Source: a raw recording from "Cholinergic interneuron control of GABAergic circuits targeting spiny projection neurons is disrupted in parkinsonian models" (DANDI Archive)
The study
The authors compare brain slices from healthy mice and Parkinson's disease model mice, asking how striatal cholinergic interneurons influence GABAergic circuits that target spiny projection neurons, and whether this differs in the models.

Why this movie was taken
It is one of many repeated trials, collected to compare acetylcholine signals in control and model mice. This is a control mouse (male C57BL/6; mouse 2, slice 3, field 2, trial 3), in a 280 µm sagittal slice. GRAB-ACh3.0, a membrane sensor that brightens on binding extracellular acetylcholine, is imaged by two-photon at 920 nm. Left: fluorescence, fixed contrast. Right: dF/F against the 3 s before the pulse, -20% (black) to +150% (white), more heavily smoothed. The field is a disc 50 µm across; corners and central dot are unscanned. 147 frames cover 0 to 7.501 s, about 51 ms apart. One electrical pulse is logged at 4.95 s, from a bipolar electrode outside the field. Frames are smoothed over three, so onset is slightly blurred; photon noise flickers; motion and bleaching are uncorrected. No cell or structure is labelled. Any drug present in this trial is not stated here.

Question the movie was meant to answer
Does the acetylcholine sensor signal change around the pulse and, if so, when, where, by how much and for how long?

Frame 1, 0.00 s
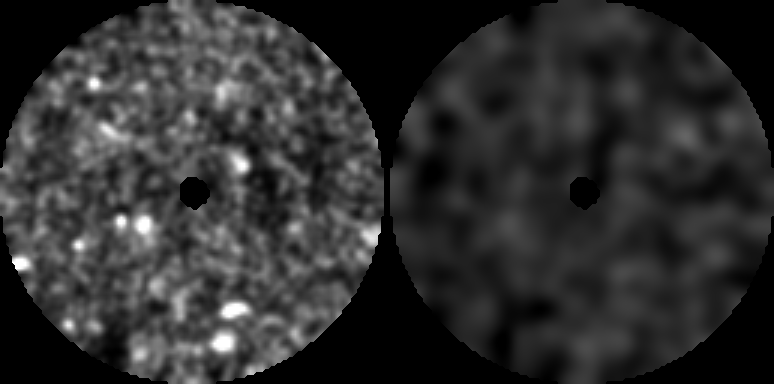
The tissue is striatal neuropil, a dense mesh of dendrites, axons and glial processes that expresses GRAB-ACh3.0 on its membranes. Its acetylcholine comes mainly from cholinergic interneurons, which are only a small percentage of striatal neurons but have enormously branched axons. In other slice work these cells fire spontaneously at a few hertz, and acetylcholinesterase rapidly clears what they release, so a low, fluctuating tone is expected. Released acetylcholine acts on muscarinic receptors on spiny projection neurons and nicotinic receptors on GABAergic interneurons and dopamine axons, which is how it can steer inhibition. The pulse at 4.95 s should drive many cholinergic axons at once, and the sensor will report how much transmitter escapes and how long it lasts in this control mouse.

For now the slice is unstimulated. The sensor fluoresces as a fine, textured mesh across the field, as expected of membranes too thin to resolve. Its fluorescence averages about 6% above the later reference window, spread over the field, with weak patches that photon noise could explain. No local release is evident. The few bright spots in the raw fluorescence are probably strongly expressing processes or autofluorescent material; being bright at rest does not make them release sites. Darker patches may be somata or unlabelled structures.

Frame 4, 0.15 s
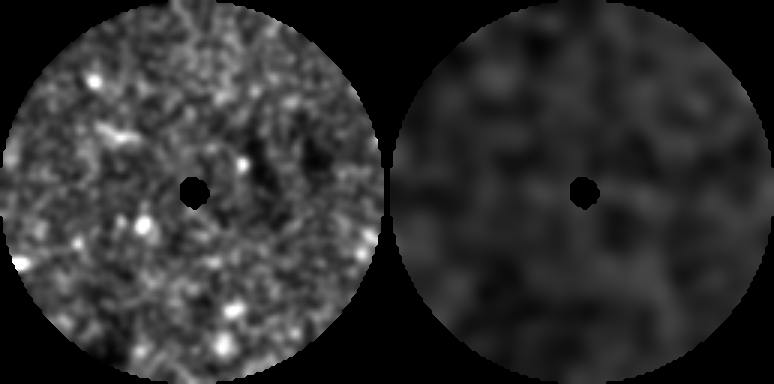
Extracellular acetylcholine shows no detectable change over these 150 ms: the neuropil still sits near its resting sensor level, and no local or field-wide release appears. The weak dF/F patches fade or reappear elsewhere within one to three frames, a brief persistence that the three-frame smoothing alone could give to photon noise. In other work, GRAB-ACh3.0 stays bright for hundreds of milliseconds or longer after binding, so a sizeable release should have held its place and outlasted this interval.

This does not mean the cholinergic axons are silent. Spontaneous spikes may be releasing small amounts that acetylcholinesterase removes before many sensors bind, or a steady tone may already be part of the baseline, which dF/F cannot reveal. The brightest spots and the short, elongated process in the raw fluorescence mostly hold their positions, which fits fixed structures rather than transient release.

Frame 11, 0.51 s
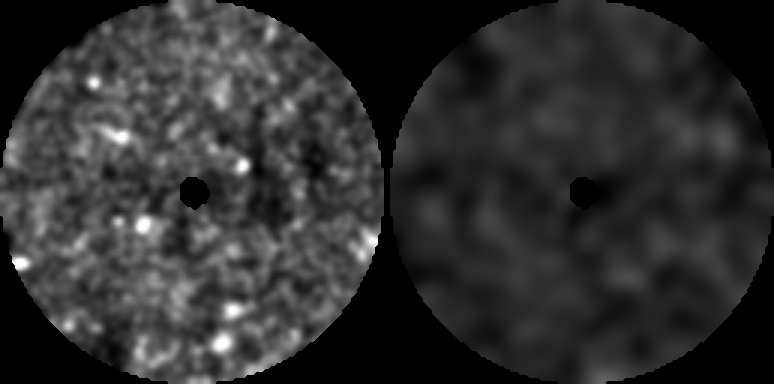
Acetylcholine in the unstimulated neuropil still shows no detectable rise, either local or field-wide. The faint dF/F patches beside the scan centre and toward the field edge are weak and mostly gone within a few frames, so they are no more than the flicker already seen.

The interval is still informative. At the few hertz reported in other slices, a cholinergic interneuron would fire about once in 360 ms, so some axons crossing this field may well have spiked. If they did, their release was probably too sparse, too unsynchronised or too quickly hydrolysed to lift the sensor above noise. Silent or severed axons would look the same.

The dF/F reference is the 3 s before the pulse, seconds later than this frame, and the field still averages about 6% above it. Resting fluorescence is therefore higher now than in that window. A fading acetylcholine tone could cause this, but loss of sensor brightness under the laser is more likely, because a repeat trial and slices from other control mice start raised by a similar few percent.

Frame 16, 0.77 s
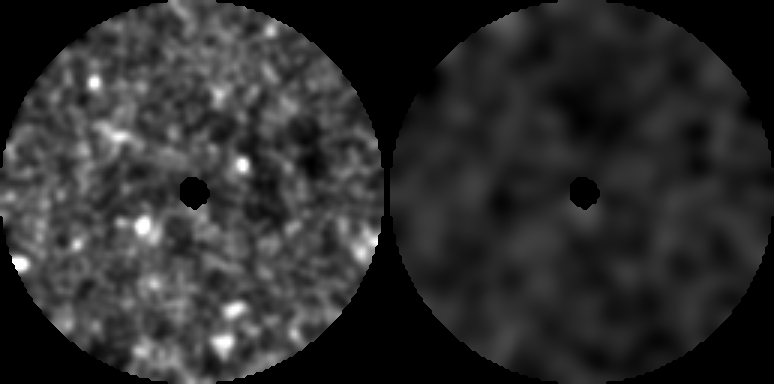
Acetylcholine still shows no convincing release across the neuropil. The field-wide sensor signal instead slips by about four percentage points between 0.51 and 0.62 s, in every part of the field, and only part of it has come back by 0.77 s. A brief drop in shared tone could do this, but so could chance or a small dip in excitation.

The nearest thing to a local rise is a spot a few micrometres across near the edge of the field, which reaches about 45% dF/F at 0.57 s, is weaker at 0.62 s and has sunk into the flicker by 0.67 to 0.72 s. A second, weaker patch appears closer to the centre at 0.67 s and fades just as fast.

A few varicosities releasing together could make such a spot, but it falls away quickly for bound sensor, and the three-frame smoothing would stretch a chance burst of photons to nearly this length. The spot also lies close to dim, sparsely labelled tissue, where dF/F is noisier. It is therefore not good evidence of release, and the second patch gives none of transmitter spreading from the first. Only a recurrence at the same place would argue for a spontaneous release site.

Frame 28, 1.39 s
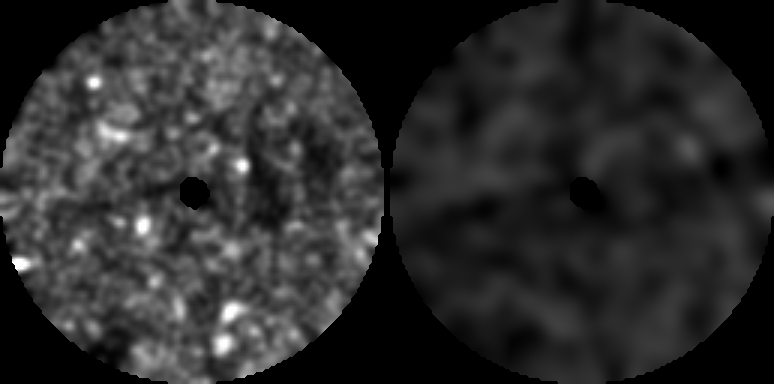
The neuropil stays at its resting acetylcholine level for another 0.6 s, with no field-wide rise and no local rise that lasts. Weak dF/F patches, such as one near the scan centre at 1.08 s, are gone by the next sampled moment about 100 ms later. At 1.39 s a faint patch sits beside the dim, sparsely labelled tissue, but it is no stronger than this flicker and does not establish a recurring release site.

At a few hertz, a spontaneously active cholinergic interneuron would be expected to fire once or more in this window. The lack of any coordinated sensor rise therefore suggests that, if axons here are firing, they are not synchronised enough to raise acetylcholine visibly across the field. Individual release events, quickly hydrolysed, could still be hidden in the noise. The brightest structures hold their places, so tissue movement is too small to mimic release.

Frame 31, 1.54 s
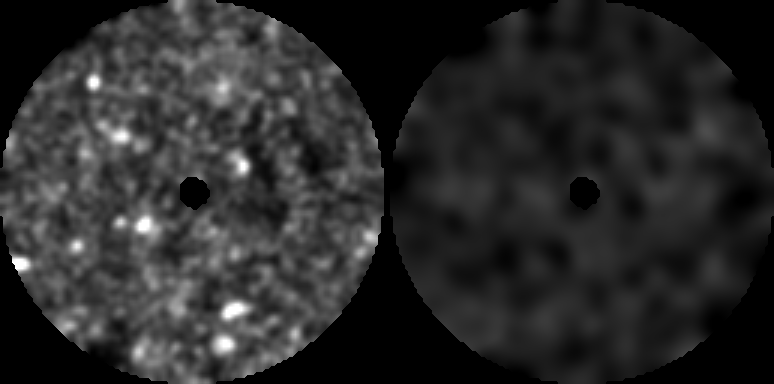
Acetylcholine stays at its resting level in the neuropil, with no field-wide rise and no local rise that builds or spreads. The faint patch beside the dim, sparsely labelled tissue is still present at 1.44 s, weakens by 1.49 s and has gone by 1.54 s. A broader, equally weak patch nearby lasts slightly longer but shifts from frame to frame without strengthening. Transmitter diffusing from a varicosity should leave a brighter centre that dims as it spreads, and neither patch does this.

A very small release is not excluded, but the three-frame smoothing and the few photons from poorly labelled membrane explain these patches at least as well. The dim area itself stays dim, so it is probably a soma or another structure with little sensor, where small fluctuations in fluorescence become disproportionately large in dF/F.

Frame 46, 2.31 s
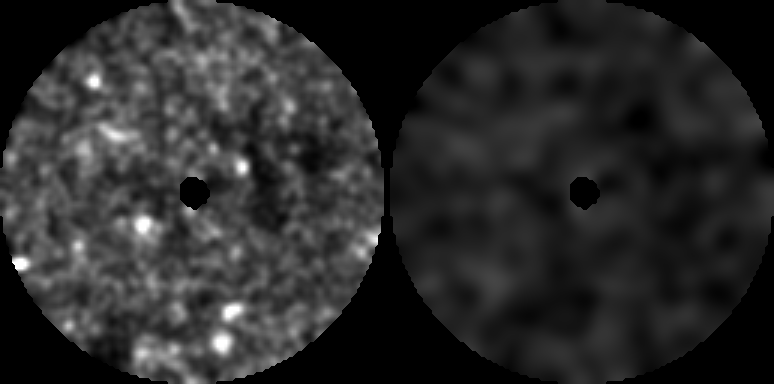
The neuropil shows no field-wide acetylcholine rise for another 0.8 s, and no local rise that lasts. A dF/F patch of about 28% forms beside the dim, sparsely labelled tissue at 1.85 to 1.90 s and has mostly gone by 2.00 s. It overlaps the place where the brief spot appeared at 0.57 s, so a small spontaneous release site there deserves suspicion. A comparably brief dip appears near the same tissue at 2.06 s, however. Release can only brighten this sensor, and a local pause in release is unlikely to darken so small a patch and reverse within about 100 ms, so noise or a slight focal flicker in poorly labelled tissue remains at least as likely.

From about 1.95 s the recording is inside the dF/F reference window, so values near zero are partly built in. Raw fluorescence has sunk by about 4 to 5% since the start and is still easing down across that boundary, smoothly and over the whole field. That is more probably gradual loss of sensor brightness than a falling acetylcholine tone, although this signal alone cannot separate them.

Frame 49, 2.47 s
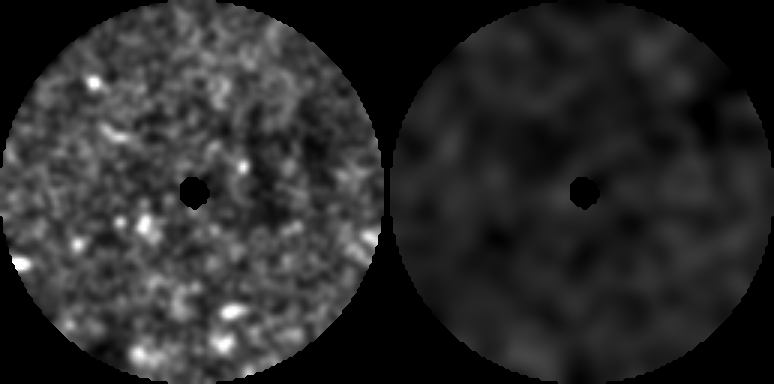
The neuropil stays at its resting acetylcholine level over these 150 ms, with no field-wide rise and no local release that builds or spreads. A weak dF/F patch beside the scan centre at 2.36 to 2.41 s has mostly faded by 2.47 s, while a dip of similar size appears toward the field edge, so both are within the usual flicker.

In the raw fluorescence, a small spot next to one of the bright fixed structures looks sharper from 2.41 s, but the more heavily smoothed dF/F shows no rise there. Acetylcholine diffusing from a varicosity should also brighten sensor on neighbouring membranes, so this is more probably photon noise on a labelled process than release. Very confined release, averaged away by the smoothing, cannot be excluded.

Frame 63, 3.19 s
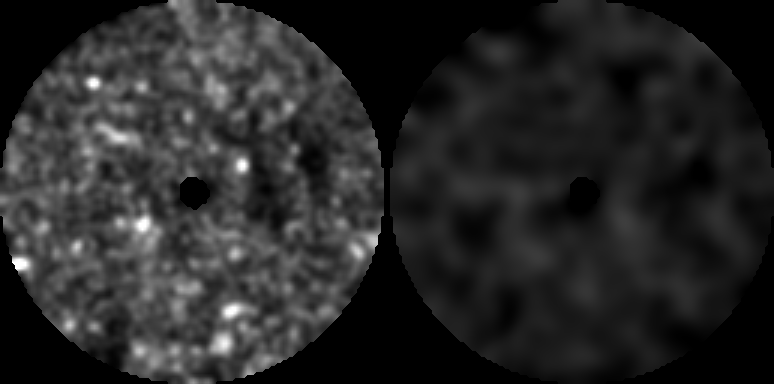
The neuropil stays at its resting acetylcholine level for another 0.7 s, with no field-wide rise and no local release that lasts. A weak dF/F patch near the dim, sparsely labelled tissue at 2.72 s is fainter and less defined by 2.83 s, and another beside the scan centre at 2.93 s has broken up by 3.08 s. They lie in different places and neither spreads, so they add no evidence for a release site.

The small spot that sharpened beside a bright structure at 2.41 s fades and reappears in place over this interval, which fits a fixed, weakly labelled process near the noise limit better than a single release. With about 1.8 s left before the pulse, sensor fluorescence is still easing down by roughly 1% per second, probably through loss of sensor brightness. Beneath that drift any tonic acetylcholine shows no abrupt change, although the sensor cannot distinguish steady tone from very little release.

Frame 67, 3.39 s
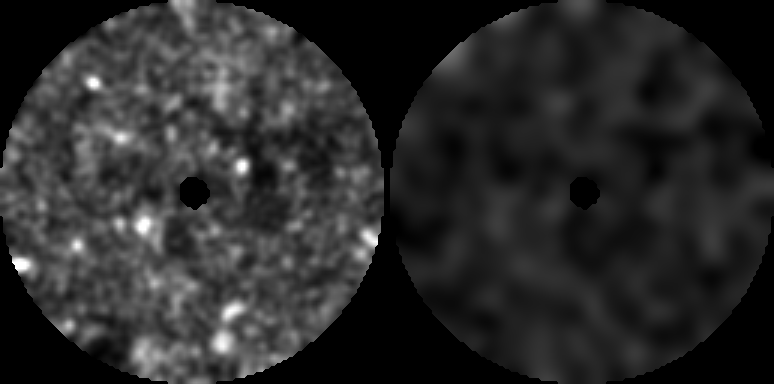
The neuropil shows no field-wide acetylcholine rise over these 200 ms. One small patch at the field edge begins to brighten in dF/F at 3.34 s and is clearest at 3.39 s, a little above the usual flicker. A few varicosities releasing there could do this, but the raw fluorescence shows no matching bright centre, and at the edge there are fewer pixels to average, so noise is larger. It is still rising as the interval ends; real release should hold its place for several more frames and reach neighbouring membrane.

Near the scan centre, a patch of neuropil becomes darker in the raw fluorescence from about 3.29 s, while the short, elongated process shrinks toward a spot. The brightest structures keep their positions, so there is little sideways movement. A slight focal shift or photon noise is more likely than a fall in acetylcholine, which should not be confined to so small a patch.

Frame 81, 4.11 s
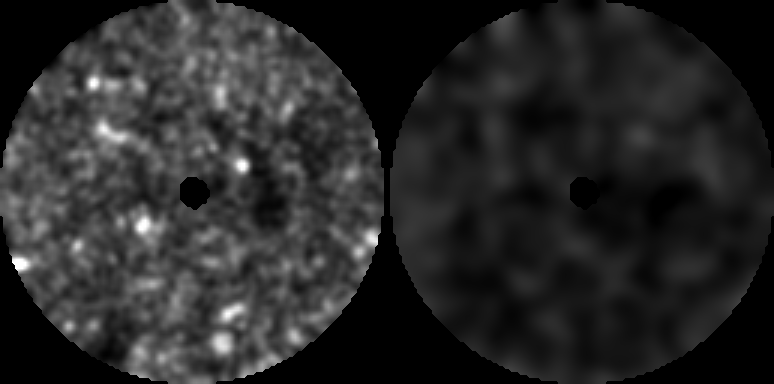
The neuropil remains at its resting acetylcholine level for another 0.7 s, with no field-wide rise and no local release that lasts. The patch that was brightening at the field edge at 3.39 s has gone by 3.49 s. Real release should have kept the sensor bright longer and reached neighbouring membrane, so this was most probably edge noise. A weak band of dF/F near the dim, sparsely labelled tissue at 3.65 s and small patches near the scan centre at 4.01 and 4.11 s are equally faint and do not build from one sampled moment to the next.

The short, elongated process is drawn out again from 3.65 s, and the neuropil that darkened near the scan centre has largely regained its texture. The earlier change was therefore reversible, which fits noise or a brief focal shift rather than a lasting loss of acetylcholine. With 0.84 s left before the pulse, the cholinergic axons show no synchronised release that could be mistaken for an evoked response.

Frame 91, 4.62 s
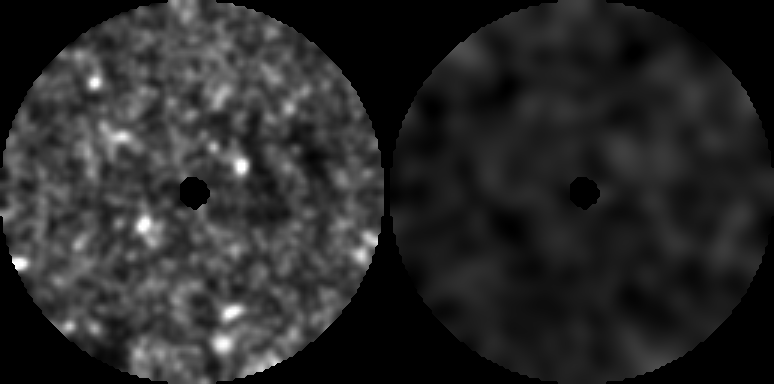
The neuropil remains at its resting acetylcholine level for another 0.5 s, with no field-wide rise and no local release that lasts. Weak dF/F beside the unscanned centre at 4.47 to 4.52 s has largely gone by 4.62 s, when another faint patch lies between the centre and the dim, sparsely labelled tissue. The first is too brief for a sizeable release, and it borders unscanned pixels, where averaging is poorer. The second has no clear bright core and is no stronger than earlier flicker. The short, elongated process fades and partly returns in place, as before.

The pulse is now 0.33 s away. In other work, recent release depresses cholinergic terminals, partly through muscarinic autoreceptors. With no synchronised release visible beforehand, these terminals are probably not freshly depressed by a large event, although ongoing asynchronous firing could still hold them partly depressed without showing here.

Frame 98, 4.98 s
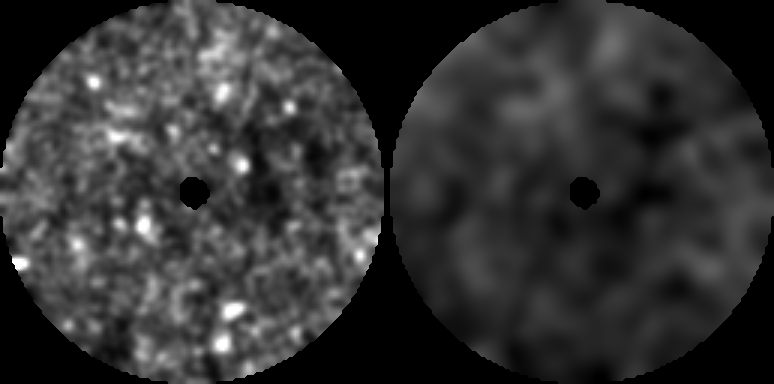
The pulse has now been delivered, and acetylcholine is beginning to rise in the neuropil. Until 4.88 s the field-wide signal stays within its resting flicker. It lifts by about 4% at 4.93 s and 12% at 4.98 s relative to the moments before, with roughly 40% dF/F in the strongest patches. The lift just before the logged pulse is probably three-frame smoothing carrying the response backward. A small patch at the poorly labelled edge of the field had already flared to about 45% at 4.78 s, too early for smoothing to explain; it stayed confined, so it is noise or at most a local spontaneous event.

Unlike that flicker, this rise appears in many places together, which points to many release sites recruited within tens of milliseconds. Most probably, the shock fires cholinergic axons directly, and calcium entry at their varicosities releases acetylcholine that binds sensor on nearby membrane. The rise is patchy, strongest from near the scan centre out to one side of the field, with a weaker area opposite. The dim, sparsely labelled tissue barely brightens, perhaps because most of its fluorescence is not responsive sensor. Uneven varicosities could also contribute, but photon noise still shapes individual patches, so they cannot yet be called release hot spots.

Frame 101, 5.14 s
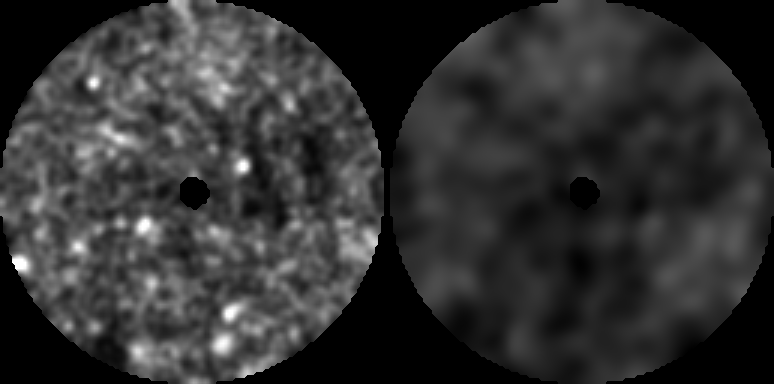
Acetylcholine stays raised across much of the neuropil, but the evoked sensor signal has already peaked and begun to fall. The field average tops out at 5.03 s, about 16% above its level just before the pulse, with roughly 50% dF/F in the strongest patches. By 5.14 s it has lost about a third of that rise. The signal outlasts the three-frame smoothing, as real sensor binding should.

This probably reflects one brief, synchronous release, after which diffusion and acetylcholinesterase begin to overtake supply. Because bound sensor takes time to dim, free acetylcholine may already have fallen further than the signal suggests. The small patches rearrange, but two broad zones stay raised: one from the scan centre out to one side, near 29% at the peak, and neuropil near the edge beyond the dim tissue, near 23%. The dim tissue itself gains only about 5%. This fits many varicosities feeding a shared extracellular pool better than a few fixed hot spots.

Most of the bright fixed structures brighten a little at the peak and dim again by 5.14 s. The change is close to their own flicker and proportionately no greater than in the neuropil around them, so they do not stand out as release sites.

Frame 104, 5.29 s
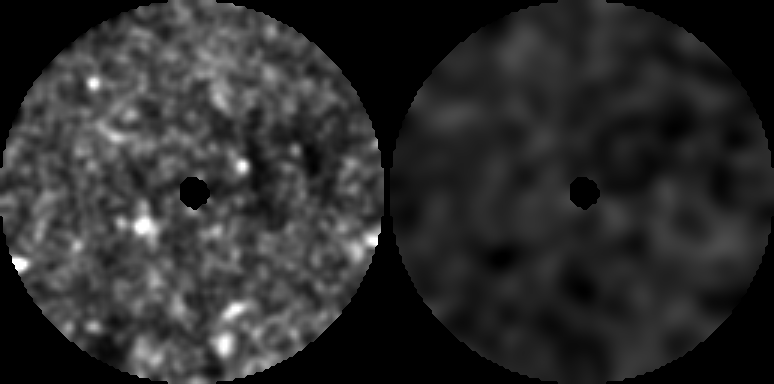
Acetylcholine clearance is now outpacing release: the sensor signal falls across the neuropil, from roughly 30% dF/F in the brighter patches at 5.14 s to about 10 to 20% at 5.29 s. The field average has halved from its peak by about 5.19 s, and a little under a third of the rise is left at 5.29 s. No second rise interrupts the fall, which fits one synchronous volley from the cholinergic axons, then hydrolysis by acetylcholinesterase and diffusion. Terminal depression or a pause in firing could also limit further release, but neither is visible here.

The two zones that responded most remain the highest, at about 8 to 9% each above their level before the pulse, while the rest of the neuropil is only about 3% above it. They have fallen roughly in step, so nothing yet shows that clearance differs between them, and the ring-like pattern near the edge beyond the dim tissue at 5.29 s is within noise.

Sensor dimming this fast, with a time constant of roughly 0.2 s, also means that even real release should fade from view within a few hundred milliseconds.

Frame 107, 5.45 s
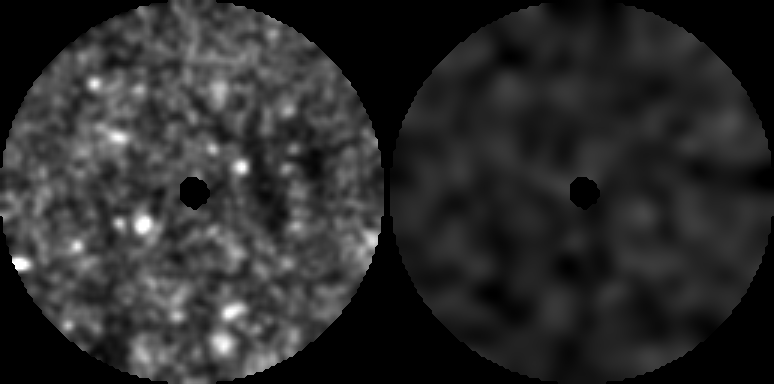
Acetylcholine is nearly cleared from the neuropil, but not completely: at 5.45 s, about 0.5 s after the pulse, the field average is still about 4% above its level before the pulse, roughly a quarter of the peak. The fast part of the fall ends by about 5.34 s, and the signal then holds almost level as a low tail, several times larger than the field-wide flicker. Acetylcholinesterase and diffusion have probably removed most of what the volley released. The tail could be residual transmitter, slowly unbinding sensor or a little late, asynchronous release.

The neuropil near the edge beyond the dim tissue is the most raised area. A patch there brightens to roughly 40% at 5.34 s, is weaker at 5.39 s and has largely gone by 5.45 s. It lies within a zone that responded to the pulse, so lingering or late release is possible. However, it neither spreads nor lasts, it is no stronger than the largest flicker before the pulse, and it sits beside bright fixed structures that dim at about the same time, so noise or a slight focal shift could explain it. No second field-wide release follows.

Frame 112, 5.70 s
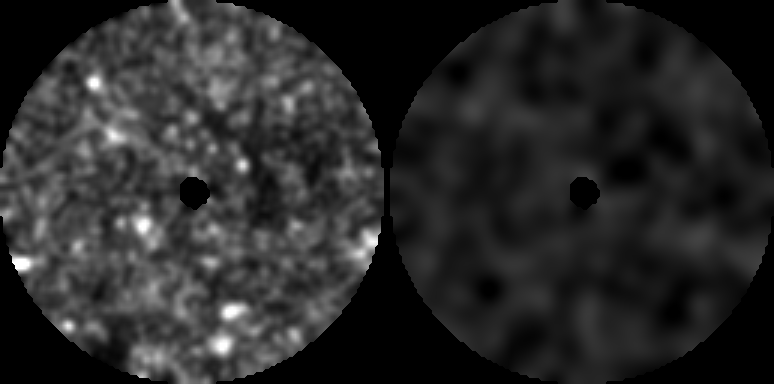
The neuropil returns to its resting acetylcholine level in this interval: the last field-wide tail, still about 4% at 5.45 s, shrinks to roughly 1% by 5.60 s and is lost in the flicker, about 0.65 s after the pulse. No late wave of release appears. This fits a single evoked volley whose transmitter has been cleared, probably by acetylcholinesterase and diffusion. A weak patch toward the edge beyond the dim, sparsely labelled tissue, roughly 10 to 20% dF/F, recurs from 5.55 to 5.70 s but shifts and changes shape. It lies in the zone that was last to fade, so a little residual acetylcholine or bound sensor is possible, but it barely exceeds the flicker.

The signal does not fall below its pre-pulse level across the field either. A pause in cholinergic firing after the pulse could lower any tone, but the dips beside the dim tissue at 5.70 s are too local to show this. Either tone did not fall much, or it contributes too little fluorescence to reveal a fall. Thin processes emerging around the short, elongated one probably reflect noise or a slight focal shift.

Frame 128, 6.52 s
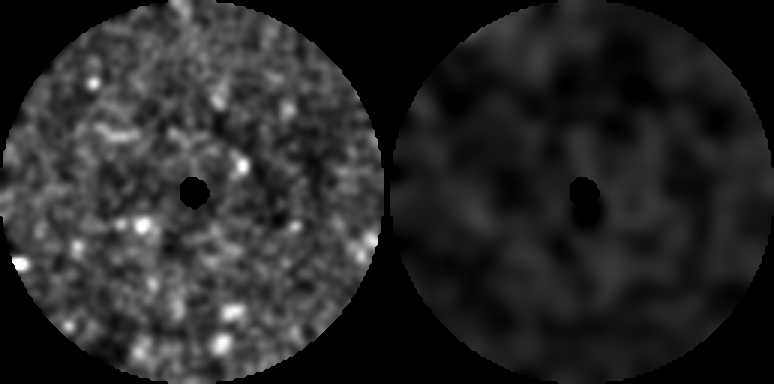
The neuropil stays at its resting acetylcholine level for another 0.8 s, to about 1.6 s after the pulse, with no late release wave and no field-wide fall that stands out from the flicker. In other work, cholinergic interneurons can pause after strong input and then fire a rebound. A rebound shared by many axons should have lifted dF/F across the field, and none appears; a weak or unsynchronised one could be missed.

The faint residual patch beyond the dim, sparsely labelled tissue does not persist in place, so it gives no sign of sustained release there. Dips around the dim tissue and scan centre, including one bordering the centre at 6.52 s, shift or vanish between sampled moments, too local and brief to show lost tone. The thin processes seen at 5.70 s are largely lost again by 5.96 s, while the bright structures hold their places, which supports noise or a slight focal shift rather than remodelling.

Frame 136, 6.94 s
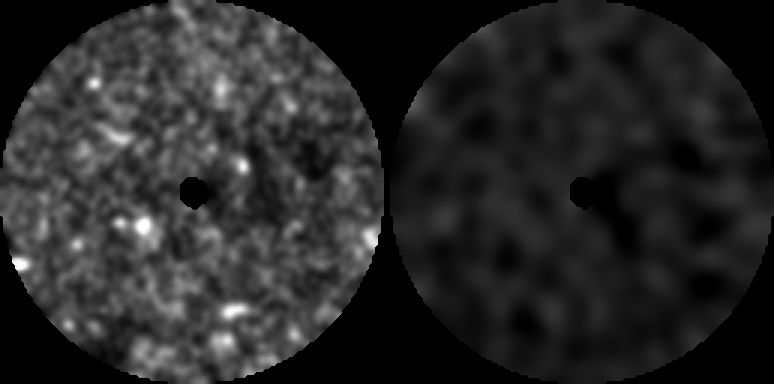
The neuropil stays at its resting acetylcholine level to about 2 s after the pulse, with no late release and no field-wide fall beyond the slow drift. A weak dF/F rise near the field edge at 6.68 to 6.73 s does not last. The dip bordering the scan centre has gone by 6.68 s. Another forms between the centre and the dim, sparsely labelled tissue at 6.78 s and extends along it by 6.94 s, while the raw fluorescence there also looks darker. Reduced release should lower acetylcholine over a wider area, so a small focal shift or photon noise in poorly labelled tissue is more likely.

Sensor fluorescence is within about 1% of its level just before the pulse, so the evoked volley left no shift in tone large enough to see. It is about 8% below the start of the recording, however, a slow decline that was mostly complete before the pulse and is probably loss of sensor brightness under the laser. The return to rest does not show that the terminals have recovered: muscarinic autoreceptors on these axons can reduce further release (PMC11865219), which only a second pulse could test.

